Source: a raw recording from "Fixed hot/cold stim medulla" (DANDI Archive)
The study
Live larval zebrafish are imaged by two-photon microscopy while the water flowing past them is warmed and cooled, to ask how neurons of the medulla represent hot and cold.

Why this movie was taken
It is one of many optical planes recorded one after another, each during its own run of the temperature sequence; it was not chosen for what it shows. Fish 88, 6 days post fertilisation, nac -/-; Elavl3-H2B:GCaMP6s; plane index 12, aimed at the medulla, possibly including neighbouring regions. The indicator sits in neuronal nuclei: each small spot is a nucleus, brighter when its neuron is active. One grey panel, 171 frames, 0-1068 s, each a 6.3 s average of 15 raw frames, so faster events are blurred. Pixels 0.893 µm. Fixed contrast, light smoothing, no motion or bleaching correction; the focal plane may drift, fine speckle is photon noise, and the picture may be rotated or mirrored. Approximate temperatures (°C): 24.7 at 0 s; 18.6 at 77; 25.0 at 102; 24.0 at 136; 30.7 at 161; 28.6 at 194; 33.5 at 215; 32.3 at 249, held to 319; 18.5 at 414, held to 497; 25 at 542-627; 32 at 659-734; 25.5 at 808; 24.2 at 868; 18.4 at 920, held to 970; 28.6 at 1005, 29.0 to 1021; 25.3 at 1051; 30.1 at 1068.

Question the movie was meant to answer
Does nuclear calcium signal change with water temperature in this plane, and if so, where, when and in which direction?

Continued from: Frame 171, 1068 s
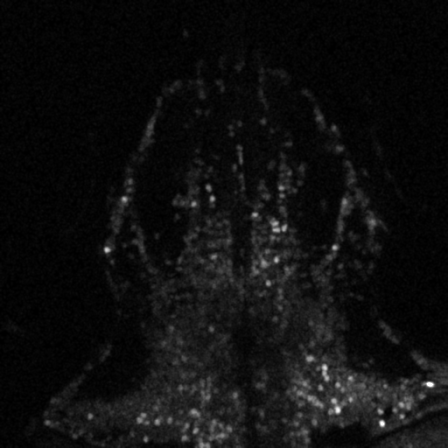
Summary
In larval zebrafish, other work shows trigeminal neurons relaying warming and cooling to the hindbrain; here, nuclear GCaMP6s reports neurons active downstream. Two clusters in the flared, rostral hindbrain switched on at 31–38 s, within about a degree of the first clear cooling, and were recruited again from about 339, 760 and 867–873 s, twice while the water was still near 29 °C. A last brief cooling (1030–1049 s) recruited them doubtfully. Lateral files and many medullary column nuclei joined as cooling deepened, near 75, 396–408 and 917 s. Once cooling stopped, the clusters and lateral files sank towards rest in steady cold (421–484 and 936–974 s), whereas medullary columns, a tight medullary group and a looser patch kept roughly 40–80% of their rise until rewarming. The decline of the stronger cluster took about 30–40 s to pass halfway, against about 6 s after a brief burst, so firing itself tapered. Sudden, brief activations also occurred around warming (107, 207, 503, 540, 647, 1068 s) and at a steady 25 °C (597 s), probably with swimming or arousal. The tissue repeatedly moved with temperature, so individual gains and losses are provisional.

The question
Yes for cooling and cold, unproven for heat. Nuclear calcium rises bilaterally in the flared hindbrain while water cools, and more lastingly in medullary columns while it is cold. The clearest comparisons are at similar depth: 735 with 760 s at cooling onset; 50 s, cooling, with 484 s, steady cold; and 924 with 459 s, both near 18.4 °C, with the clusters much brighter at the end of cooling than after 45 s of hold. Activity at 27.5 °C but quiet near 24.5 °C (785–854 s) also favours falling temperature over absolute cold in the flared cells. Swimming was not recorded, so sensory and behavioural drive remain unseparated. Medullary nuclei brightened at 207–220, 647 and 1068 s during fast warming, but briefly and with movement. Another plane of the same fish (index 4) holds a bilateral group that stays bright through much of the first hot hold, but it also responds to cold; no comparably sustained bilateral heat response appears here.

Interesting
1. Cooling and cold seem to be carried by different cells: flared clusters adapt, medullary columns persist, and lateral files join late but then adapt. Moderate confidence in the split, low in its mechanism. Cooling steps of varied rate and depth, with depth-corrected single-cell tracking, would test it.

2. One flared cluster was usually stronger. This could reflect lateralised input, a tilted plane or uneven flow. The asymmetry is clear, its cause uncertain. Volumetric imaging, several fish and reversed flow would separate these; trigeminal ablation on one side would test the input.

3. Brief activations reach the cold-recruited regions, mostly around warming, but once (597 s) without a scheduled temperature change. At 207 s the medullary part began on one side, as a turn might. A shared motor or arousal signal may be involved. Good confidence in the events, low in their cause or in the same cells taking part. Tail or fictive-swim recording, a calcium-independent nuclear marker and imaging with movement blocked would test it.

